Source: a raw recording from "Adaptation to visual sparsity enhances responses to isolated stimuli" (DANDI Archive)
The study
The authors image genetically targeted neurons of the fly's motion-vision pathways by two-photon microscopy while a living, head-fixed fly views light and dark patterns. They ask how ON (brightening) and OFF (darkening) pathway neurons adapt to stimulus sparsity, that is, whether contrast changes are rare and isolated or dense.

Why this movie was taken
It is one recording of many, across several cell types, and was not chosen for what it shows; it may be uneventful. A SPARC-labelled subset of direction-selective T4/T5 neurons expresses GCaMP6f (brighter = more calcium) in a female aged 2-7 days (metadata: R59E08 SPARC-I-GC6f, R42F06, nSyb-PhiC31). One optic-lobe plane. Top: fluorescence, background subtracted. Bottom: change from each pixel's clip median (grey none, white brighter, black dimmer). The clip is the first minute (0-59.69 s) of 17 min; 195 frames, each averaging 4 raw frames, about 0.31 s apart at the stated 13 frames/s (the file also carries a conflicting rate of 3). Scale, stimuli and stimulus times are not recorded; the picture may be rotated or mirrored. Speckle is photon noise; paired black and white edges may be tissue motion; faint stripes may be stray stimulus light. Bleaching is not corrected.

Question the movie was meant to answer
Do the labelled neurons change their calcium signal during visual stimulation, and if so where, when and in which direction?

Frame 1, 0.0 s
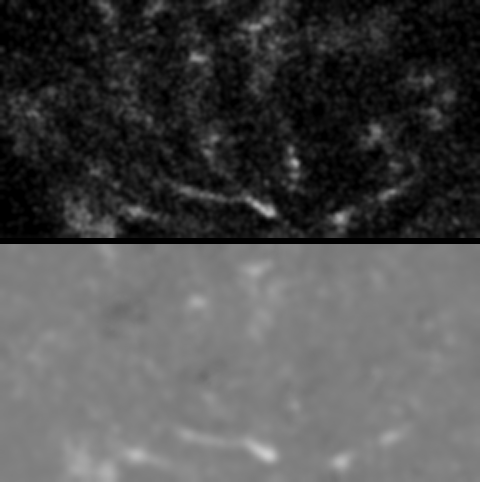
T4 and T5 neurons compute local motion direction in the fly's optic lobe. From other work, T4 dendrites in medulla layer 10 collect ON-pathway input, and T5 dendrites in lobula layer 1 collect OFF-pathway input (PMC6361130). Both compare signals arriving with different delays from neighbouring points in space, and send axons to one of four lobula plate layers, each tuned to one direction (PMC7069908). When excited, they let calcium in, and GCaMP6f reports this as brightening. The experiment probes whether responses to contrast changes depend on how rare or dense those changes are.

SPARC has labelled only some of these cells, so the frame shows scattered patches, probably dendritic tufts or axon terminals, and a few thin neurites rather than filled layers. T4 cannot be told from T5 here.

At the start, calcium appears unevenly raised: the thin neurites and nearby compact spots along one edge of the plane are clearly above their clip median, with a few weaker patches deeper in the field, while most of the tissue sits near its median. These cells may be responding to a stimulus or to scan onset, but small focus drift or later bleaching could also make the first frame bright. One frame cannot separate these. Repeated rises at fixed sites would favour calcium; a fast fall alone would not, because refocusing can do the same.

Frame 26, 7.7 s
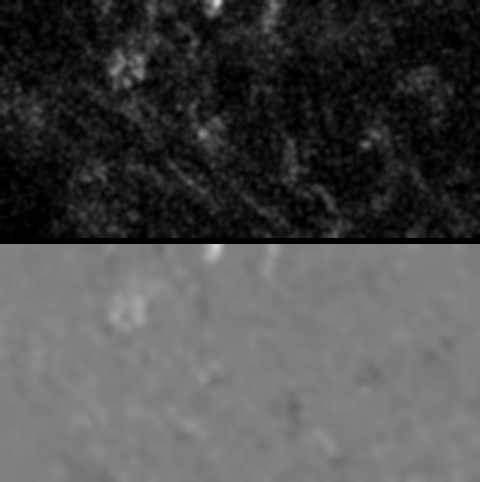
The labelled T4/T5 cells raise calcium one small patch at a time rather than together. A cluster near the top of the plane and a compact patch on the far side are high at 1.2 s and decline over the next few seconds. A bead row with an arched process brightens for a moment at 3.1 s, and a central patch peaks near 3.7 s. A granular patch that was below its median at the start then rises, is strong by 6.5 s and stays raised at 7.7 s, as a spot at the upper edge brightens for a second time after a first rise near 6 s. Several patches keep their place as they brighten or fade while their neighbours stay near baseline, which favours local calcium signals over whole-plane motion or bleaching. Probably each patch is an arbor with its own receptive field and preferred direction, driven as contrast reaches it, but stimulus times are unknown and spontaneous activity remains possible.

The bright neurites of the first frame were gone by 2.5 s, but differently angled fibres now show there, so a focus shift may explain their quick loss.

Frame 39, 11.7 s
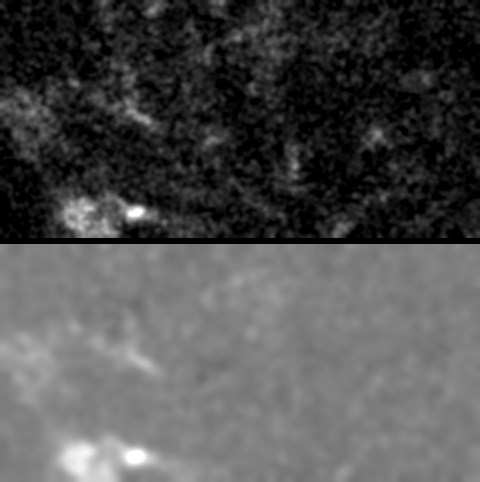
Calcium has just risen sharply in a new group of T4/T5 processes, after about three seconds in which most of the plane stayed near baseline. The granular patch and upper-edge spot that were active at 7.7 s had faded by 8.9 s, so those responses lasted only seconds.

Between 11.1 and 11.7 s, a granular arbor at the lower edge and a very bright compact spot beside it rose together. An arched process seems to join them, so they may be one cell's arbor and its neurite, though several cells could contribute. A short fibre and a diffuse patch on the same side rose more weakly, while the rest changed little.

The arbor was already faintly visible, and landmarks elsewhere kept their places, which favours calcium entry over a focus shift, though local movement could have brought the compact spot into plane. Neighbouring receptive fields were probably driven together by a contrast change, but spontaneous firing remains possible.

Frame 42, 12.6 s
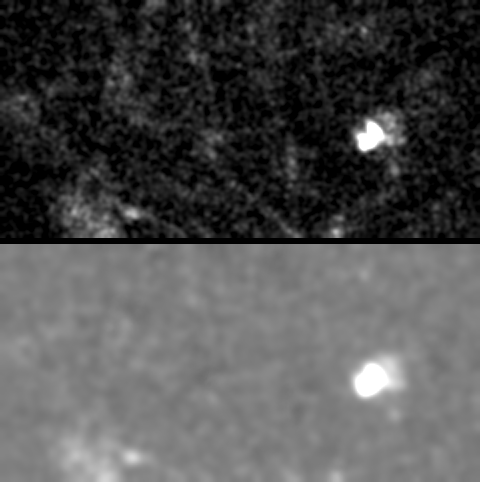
Calcium entry has ended in one group of T4/T5 processes and begun in another across the plane. The lower-edge arbor and its compact spot stayed high until 12.0 s. The spot then dropped sharply by 12.3 s, while the arbor faded more gradually and is still above its median; the weaker fibre and diffuse patch are nearly back to baseline. GCaMP6f itself takes a few tenths of a second to decay, so influx probably stopped around 12.0 s.

On the far side, a patch faintly visible at 11.7 s brightened slightly by 12.3 s, then jumped within one frame to a lobed, very bright core that saturates the display, with a weaker granular fringe. The patch kept its place, as did a short process nearby, so strong calcium entry fits better than movement, though a local focus change could add to it. The core may be a terminal or a dense dendritic tuft. Contrast reaching a different receptive field could explain the handover, as could independent spontaneous activity.

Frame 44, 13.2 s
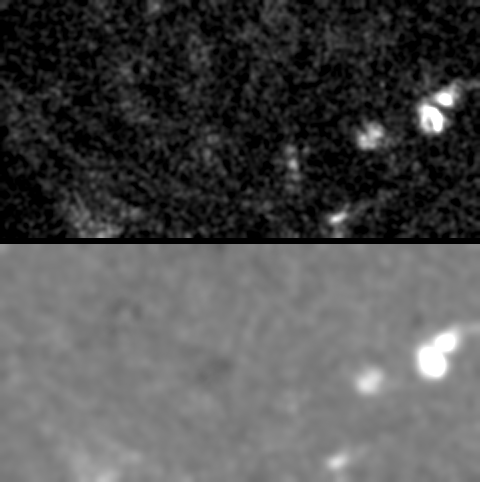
Calcium entry has passed from one T4/T5 patch to its neighbours, each strong rise lasting about a second at half height. The lobed core stayed near saturation until 12.9 s, then fell by about half while keeping its place and outline. That fits influx stopping and GCaMP6f decaying better than the core leaving the plane. Its weaker fringe faded earlier and is almost gone.

Before the core fell, two adjacent compact compartments beyond it began to brighten at 12.9 s, and both are very bright by 13.2 s, with a faint fibre leading away. They may be lobes of one terminal or two cells' arbors. A tapered spot on a thin process near the lower edge also brightened at 12.9 s and has since dimmed slightly; it may be a neurite of one of these cells, though a small local shift could contribute.

The order so far, lower-edge arbor, core, then this pair, crosses most of the plane in about 1.5 s, as a moving edge crossing successive receptive fields might produce. Three groups cannot exclude chance or spontaneous firing.

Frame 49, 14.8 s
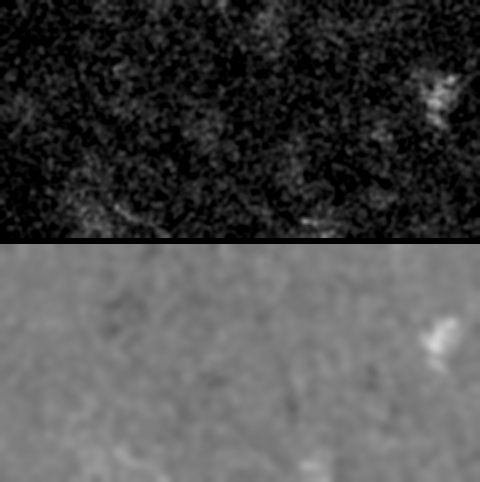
Calcium entry into the paired T4/T5 compartments has stopped. Both stayed very bright until 13.5 s, then dropped by 13.8 s while keeping their outlines and further by 14.2 s, as expected when influx ends and GCaMP6f decays. The earlier core has almost faded too. No comparably strong group followed, so the sequence across the plane went no further; the pair lies near the field's margin, where any next step could go unseen.

At 14.5 s signal rose again at the pair's site, then weakened by 14.8 s. This may be a second, smaller bout of calcium entry, but the active structure is now a row of small lobes that also fills the former gap. Meanwhile the beaded neurite nearby has dropped below its median, the lower-edge spot has become short bars, and a thin fibre has appeared on the far side. Together these suggest a slight focus shift, probably exposing other branches or neighbouring arbors still high in calcium. The bars' shape therefore says little about calcium, although the spot's first jump at 12.9 s came while its surroundings held still and is better evidence of entry.

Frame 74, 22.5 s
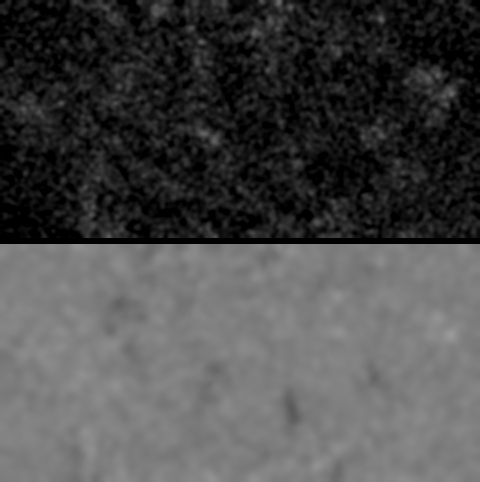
The T4/T5 plane has returned to low calcium with no new strong bout across the arbors. Only the row of lobes at the pair's site carried on: it weakened from 16.0 s and was almost at baseline at 16.9 and 17.5 s, but rose again at 17.8 s, nearly as high as at 15.4 s, before fading by 18.8 s. Only a trace remains now. GCaMP6f decay alone could not produce these returns, so calcium entry there was probably repeated, with slight focus changes adding to the flicker.

Small spots at the upper edge rose at 16.0 s and, farther along, at 18.5 s. A weak patch on the side away from the lobes rose at 20.0 s; these may be minor responses.

The beaded neurite was visible near its median from 18.5 to 21.2 s, then vanished by 22.5 s, while a few scattered patches also dipped. Much the same sites were dark at 14.8 s, so a recurring focus shift explains the neurite's loss better than inhibition. The granular patch has been similarly low for most of the past ten seconds, so its dip is ordinary quiet rather than a new fall. The quiet could reflect a stimulus gap or non-preferred motion.

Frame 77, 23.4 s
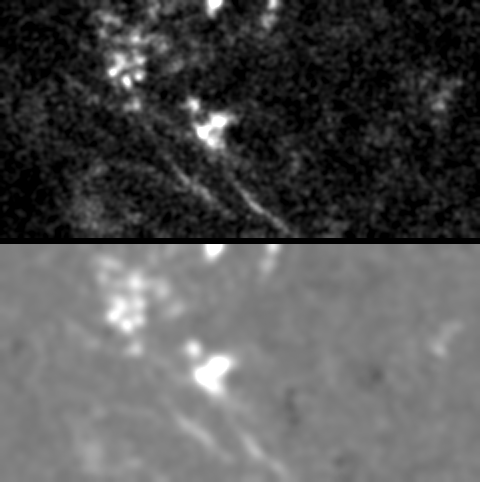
Calcium has surged through several T4/T5 arbors within a second, ending the quiet. A branched spot at the earlier pair's site rose first at 22.8 s and has since faded. By 23.1 s a cluster of small beads across the plane had jumped, along with an oblique fibre. By 23.4 s the cluster remains bright and its fringe has broadened, while a lobed central patch and two upper-edge spots have risen abruptly.

A second fibre now brightens below the central patch, and the first can be traced faintly toward the cluster. Each is probably the neurite of a cell whose arbor is active, which would mean calcium rises along neurites too. The arbors kept their places and the beaded neurite's site is still dim, so calcium entry explains this better than refocusing.

Activity has stepped from the cluster to the centre in one frame, perhaps as a contrast edge moves between receptive fields, although the early spot on the opposite side does not fit a single sweep and spontaneous firing remains possible. The cluster is the granular patch active at 6.5 s. It had been quietly low for many seconds before this, so its dip at 22.5 s needs no inhibition.

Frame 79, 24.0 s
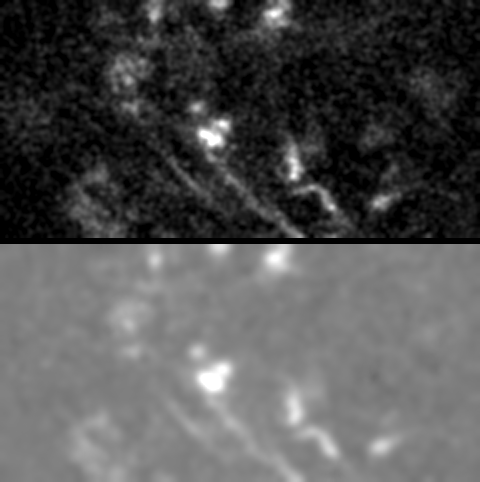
Calcium entry in the beaded cluster of T4/T5 processes has largely ended, while the central arbor went on to peak and a further group beyond it has begun to rise. The cluster dropped steeply by 23.7 s in the same place, as expected from GCaMP6f decay after influx stops. The central lobes and their small satellite rose further at 23.7 s, then weakened by 24.0 s. The second fibre brightened and dimmed with them and now reaches almost to the lobes, which strengthens the guess that it is that arbor's neurite and shares its calcium rise.

At 24.0 s a short bar, an arched process and an oblong spot appeared beyond this fibre, as one upper-edge patch strengthened. The bar lies at the site of the beaded neurite, which was dark a frame earlier, and it and the arched process rose together and strongly, so these are probably newly active cells. A small tissue or focus shift may add to their appearance, since the first fibre nearly vanished at 23.7 s and then returned, and the second has shifted and broadened. With the cluster first, the centre next and this group last, the front of activity is moving across the plane.

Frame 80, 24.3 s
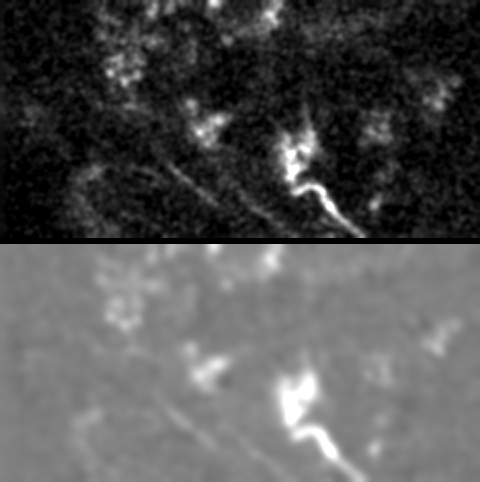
One T4/T5 arbor has surged in calcium as the central arbor declines. The short bar of 24.0 s is now part of a two-pronged, branched arbor near or at display saturation, and the arched process, in nearly the same place, has brightened along its length and can be followed from the arbor's base to the lower edge. They are probably one cell's arbor and neurite, depolarised together so that calcium enters throughout; at this frame spacing, no direction of spread can be read.

The central arbor has fallen to less than half its peak, shrinking to granules but still well above its median, and the second fibre has faded with it, further supporting that pairing. Two granular patches on the far side rose modestly, so the front that moved from the cluster to the centre is still moving outward.

Several patches moved slightly the same way and the oblong spot shrank, so a small tissue or focus shift may have revealed the second prong. Even so, the strong joint rise of arbor and neurite favours calcium entry. Stimulus drive remains unproven.

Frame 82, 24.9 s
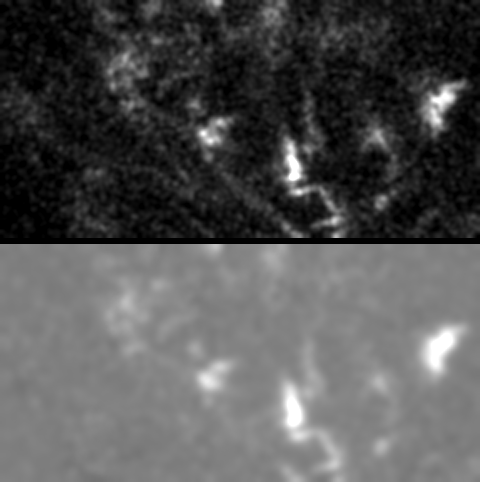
Calcium entry is passing from the two-pronged T4/T5 arbor to a far-side arbor at the site of the pair that fired at 13.2 s. The outermost granular patch, only modestly raised at 24.3 s, brightened at 24.6 s and by 24.9 s is a lobed structure near display saturation. It stays in much the same place, so strong calcium entry explains it best. The granular patch between the two, at the earlier core's site, also rose at 24.6 s but more weakly and has dipped.

Cluster, central arbor, pronged arbor and far-side arbor have now peaked in turn across most of the plane, in about 1.5 s. The order and pace suit a moving edge crossing neighbouring receptive fields, and the travel is in the same sense as at 11.7–13.2 s, now with mostly different arbors. Spontaneous activity is less likely to run in such order, but cannot be ruled out without stimulus times.

In the pronged arbor, the second prong and the arched neurite dimmed while the first prong stayed very bright. Calcium may clear faster from the thin neurite, which has more membrane for its volume. However, the neurite's lower course now kinks and shows a side branch, so a slight focus shift probably contributes. The upper-edge spots are fading, while the central patch is still clearly above its median.

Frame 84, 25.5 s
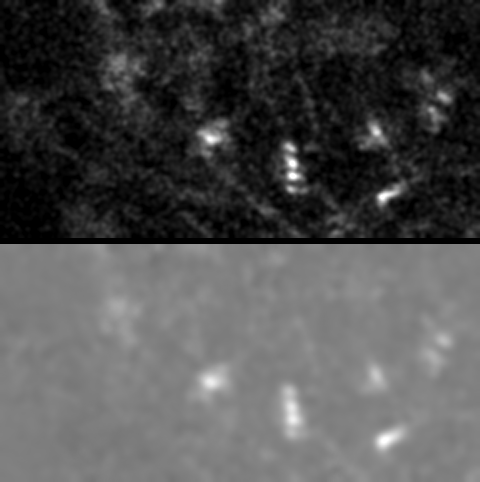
Calcium entry has stopped in the far-side T4/T5 arbor, while a small process near the lower edge is now taking calcium in. The far-side arbor weakened by 25.2 s, when it resolved into two lobes like those of the earlier pair, and by 25.5 s only dim granules remain at the same site, so its bout lasted about three quarters of a second at half height. The first prong is fading more slowly, into a row of four beads. These may be varicosities that hold calcium longer than the membrane between them, although a slight focus shift could also break up its outline. The arched neurite was reduced to traces by 25.2 s.

The lower-edge process was a dim spot at 24.9 s, brightened at 25.2 s and is now a short bright bar. It lies where the oblong spot appeared at 24.0 s, so this may be a second, stronger rise, though its lengthening could partly be refocusing. The patch between the prong and the far-side arbor has brightened again after its dip. The central patch stays raised, suggesting prolonged or repeated entry.

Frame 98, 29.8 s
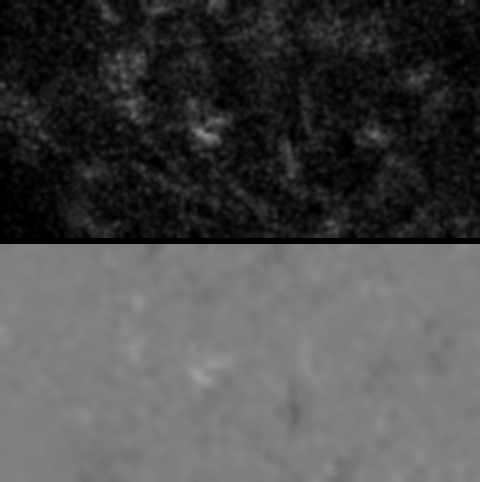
The labelled T4/T5 cells are returning to low calcium, at different rates in different compartments. The lower-edge process dimmed by 26.2 s and was gone by 27.1 s. The four-bead row declined much more slowly, remaining bright at 27.1 s and slightly above its median at 29.2 s. GCaMP6f decay alone is too fast for this, so calcium probably kept entering or cleared slowly there. The beads kept their places as they dimmed, which supports real varicosities over an outline broken up by refocusing, as the 25.5 s note allowed.

The central arbor weakened by 26.2–27.1 s, rose again at 27.7 s and then declined, favouring repeated entry over one long bout. A granular far-side patch rose modestly at 27.1 s.

At 29.8 s the beads have given way to a faint, smooth process partly below its median. Neighbouring sites dip only weakly, so a small focus shift is likelier than inhibition. The renewed quiet could reflect a stimulus gap, but stimulus times are unknown.

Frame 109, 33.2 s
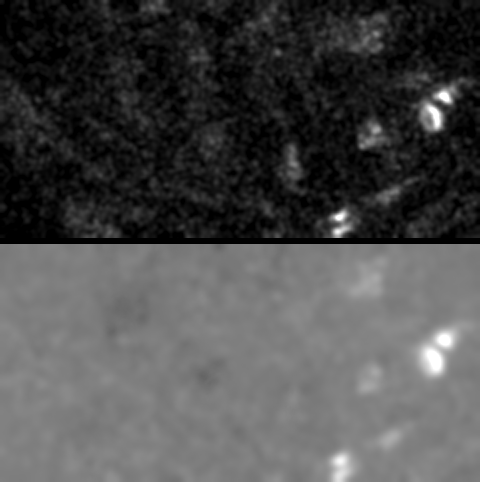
The T4/T5 cells on one side of the plane have resumed strong calcium entry after a few quiet seconds. The oblique process that fired at 25.5 s rose again at 32.0 s and peaked at 32.3 s. It dropped by nearly half at 32.6 s as a lower-edge spot roughly in line with it surged. Two adjacent compartments farther up, dimly visible at 32.6 s, jumped within one frame to near saturation at 32.9 s and remain so at 33.2 s. Because they were already outlined in the same place, calcium entry explains their rise better than refocusing. Two granular patches nearby are rising modestly.

The combination resembles that of 12.9–13.2 s: the compartments match in place, shape and dim interior, so the same structures are very probably firing again. This time the far-side pair leads instead of following. Recurrence would suit a repeated stimulus or linked inputs, but two bouts cannot exclude spontaneous activity.

The lower-edge spot has become two bars, so a small focus shift probably contributes to its shape. The central arbor, weakly raised at 31.1 s, is back at its usual quiet level, slightly below its clip median. The bead row was visible again by 30.5 s near its median, supporting refocusing rather than inhibition at 29.8 s.

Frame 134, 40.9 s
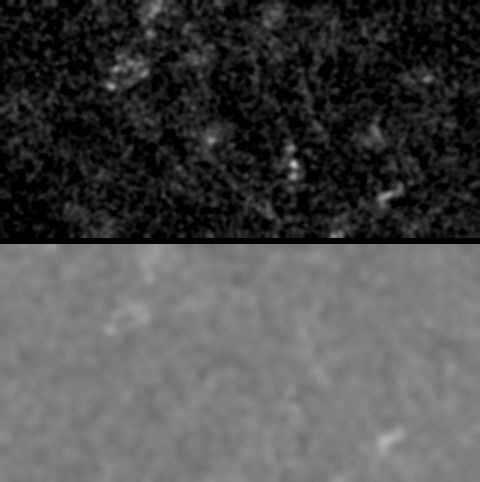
Calcium entry in these T4/T5 cells crossed the plane from the pair toward the opposite side, then returned at the pair's site and largely stopped. The lobed core that fired at 12.6 s fired again, near saturation at 33.5 and 33.8 s, as the pair dimmed. The lower-edge arbor on the other side followed, peaking at 34.2 s with a long fibre, and the diffuse patch beyond it at 34.8 s; these had neared baseline by 35.7 s. The same groups fired at 11.7–13.2 s in the opposite order, arbor, core, then pair. A contrast edge passing the receptive fields the other way could produce this reversal, and independent spontaneous firing is less likely to, but stimulus times are unknown.

The pair's site rose again from 34.5 s. At 35.7 s a convoluted process filled the gap between the compartments, and at 36.0 s it peaked, while a few upper-edge and central sites rose weakly at 35.4 s. A second bout at this site also followed the 13.2 s firing, which suggests a neighbouring branch or cell; a focus shift probably helped expose it, since the bead row blurred meanwhile. Only traces remained at 38.5 s, after the beads had reappeared and risen briefly.

Now only a short bar along the earlier oblique fibre and a granular patch across the plane are modestly raised, perhaps weak responses.

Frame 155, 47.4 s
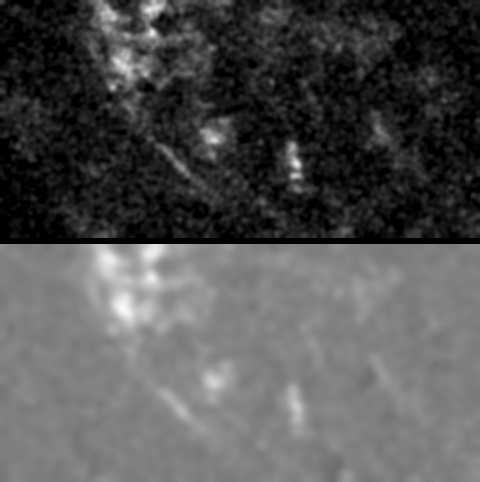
Calcium entry in these T4/T5 cells has crossed the plane from the far side to the granular arbor, arbor by arbor. First, the pair's site was near saturation at 41.8 s, just after a modest rise of the granular arbor at 41.5 s, and was quiet by 43.7 s. The lobed core then fired for a third time, saturating at 45.2 s together with a ring-like patch at the upper edge, to which a thin process seems to join it. It fell below half height by 45.8 s, leaving an oblique fibre, perhaps its neurite.

The bead row and its arched neurite jumped together within one frame at 46.5 s, as at 24.3 s, which strongly supports one cell. An upper-edge patch followed at 46.8 s and the central arbor at 47.1 s. By 47.4 s the granular arbor and its upper-edge neighbours have surged, with a straight fibre leading away from them.

Most of these arbors fired at 23.4–24.6 s in the opposite sense, from granular arbor to centre, beads and core. A contrast edge moving the other way across their receptive fields would fit. A weak early rise at the lower-edge arbor does not, and without stimulus times spontaneous activity remains possible. The sites held their places, so refocusing is at most a minor contributor.

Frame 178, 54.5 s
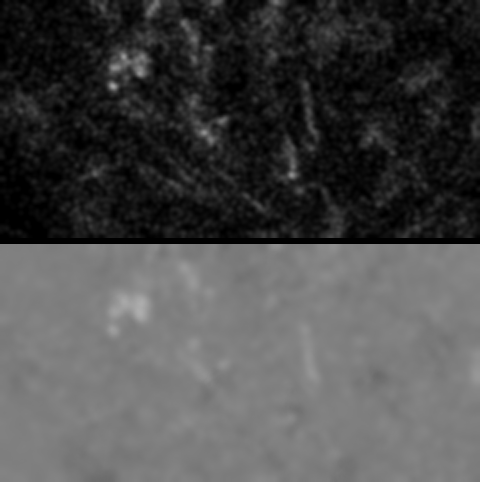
The broad T4/T5 calcium surge has subsided, but some arbors fired on or fired again. The upper-edge patches fell from their 47.4 s peak over the next few seconds and the straight fibre faded with them. The granular arbor stayed raised until 52.6 s, neared baseline at 53.2 s and is modestly raised again now. The central patch peaked at 49.2 s, sank by 51.4 s and rose again to a lower peak at 52.6 s. A thin fibre continues from it toward the lower edge, strengthening its case as that arbor's neurite, though the fibre's brightness does not follow the patch closely.

The bead row peaked at 48.6 s, was close to its median at 50.8 s, then was very bright at 52.3 s and again at 53.2 s. The beads stayed distinct and in place between peaks, so repeated calcium entry explains this better than refocusing. The second rises of beads and centre came within a third of a second of each other, as if the two cells shared a renewed drive, though spontaneous firing could also produce this.

By 54.5 s a thin, smooth process replaces the beads, as at 29.8 s, so a focus shift probably exaggerates their latest fall.

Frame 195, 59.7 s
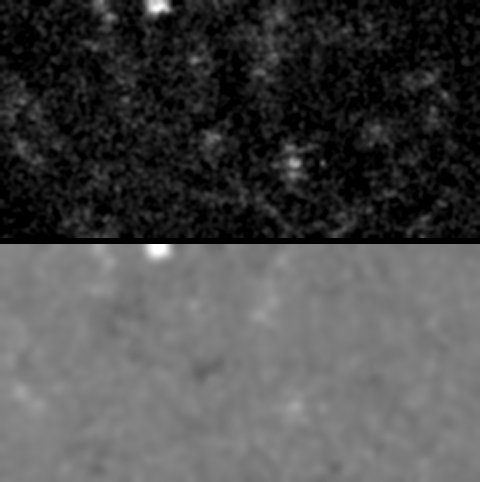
Calcium entry in the T4/T5 plane has narrowed to one compact process at the upper edge, while most labelled cells sit near baseline. The granular arbor stayed raised, with a brief dip near 55.3 s, until 56.3 s and was weak by 57.2 s, so its last activity covered about two seconds, longer than GCaMP6f decay alone. It is now slightly below its clip median, which is its usual quiet level.

At 55.4 s the beads and central patch vanished together, then returned, which supports a focus shift at 54.5 s. The beads were bright at 56.3 s and near their median at 57.2 s; this may be another bout, or the tail of the 53.2 s one brought back into focus.

The upper-edge process, faint at 54.5 s, was very bright at 57.8 s, lost at 58.8 s and is now saturated. That suggests two bouts, but the tissue jumped sideways at 58.8 s and could have carried it out of the field.

Over this minute, the clear changes are brief local rises. Many came in four volleys that crossed the plane arbor by arbor, two in one sense and then two in the reverse, which suits moving contrast better than unrelated spontaneous firing. The few dips are quiet sites returning to a level below their own median, or refocusing, rather than clear inhibition. Without stimulus times, visual drive remains likely but unproven.

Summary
T4 and T5 cells compute local motion direction. From other work, each compares differently delayed ON (T4) or OFF (T5) inputs from neighbouring points in space, and excitation raises calcium, which brightens GCaMP6f. Here the sparse labelled arbors fired in bouts of about a second, and many bouts were ordered into four volleys, each crossing the plane in roughly 1.5–2 s. At 11.7–13.2 s the lower-edge arbor, the core and the compartment pair fired in turn. At 23.4–24.9 s the granular cluster, the central arbor, the two-pronged arbor with its arched neurite, and the pair's site followed in the same sense. At 32.9–34.8 s the pair, the core, the lower-edge arbor and a diffuse patch fired in the reverse sense, and at 45.2–47.4 s so did the core, the beads of the pronged arbor, the central arbor and the granular cluster. Beads and centre rose again near 52–53 s, and an upper-edge process ended the clip. Optic-lobe neuropils map neighbouring points in space onto neighbouring columns (PMC5582866), so edges moving across the fly's view in opposite directions would explain the volleys; that is an inference. Slight focus shifts also made thin processes appear and vanish.

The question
Partly answered. Labelled neurons clearly change calcium, and the strong changes are rises: the core at 12.6, 33.5 and 45.2 s, the pair at 13.2 and 33 s, the two-pronged arbor at 24.3 and 46.5 s, and the beads at 48.6, 52.3 and 53.2 s. Most fall within about one to a few seconds while neighbours stay quiet, so bleaching or whole-plane motion cannot explain them. The first frame's bright neurites are less secure. Dips are no evidence of inhibition: repeatedly active sites rest below a median raised by their own activity, and refocusing hides others. The ordered, reversing volleys make visual drive likely. Another fly's first-minute recording of the same cell classes also has moving volleys in opposite senses starting near 23 and 32 s, but its other bouts do not match this clip, so this is supportive rather than decisive. Without stimulus times the movie cannot prove the drive, nor address direction tuning, ON versus OFF or adaptation.

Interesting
First, the lower-edge arbor, core and pair fired in one order at 11.7–13.2 s and in the reverse order at 32.9–34.2 s. The recurrence is secure, and a moving stimulus is the likeliest cause. Yet from other work a T4 or T5 cell responds mainly to one direction, so its firing in both passes is puzzling. The passes may lie across these cells' preferred axis, or each patch may contain several cells. Aligning all 17 minutes to the stimulus log would test it.

Second, the volleys recruited partly different cells. The cluster, centre and pronged arbor dominated the second and fourth, and the lower-edge arbor and pair the first and third, while the core joined most strongly in the first, third and fourth. The sets may differ in contrast polarity, T4 against T5, or in preferred direction. This is a guess from four volleys; separate ON and OFF edges shown in each direction would test it.

Third, the two-pronged arbor and arched neurite rose together at 24.3 s and again at 46.5 s, so one cell is very likely. The neurite faded well before the arbor the first time and only slightly before it the second. Faster clearance from a thin process, or prolonged entry in the arbor, could cause this, and focus shifted too; fast volumetric imaging with a calcium-insensitive second fluorophore would separate them.

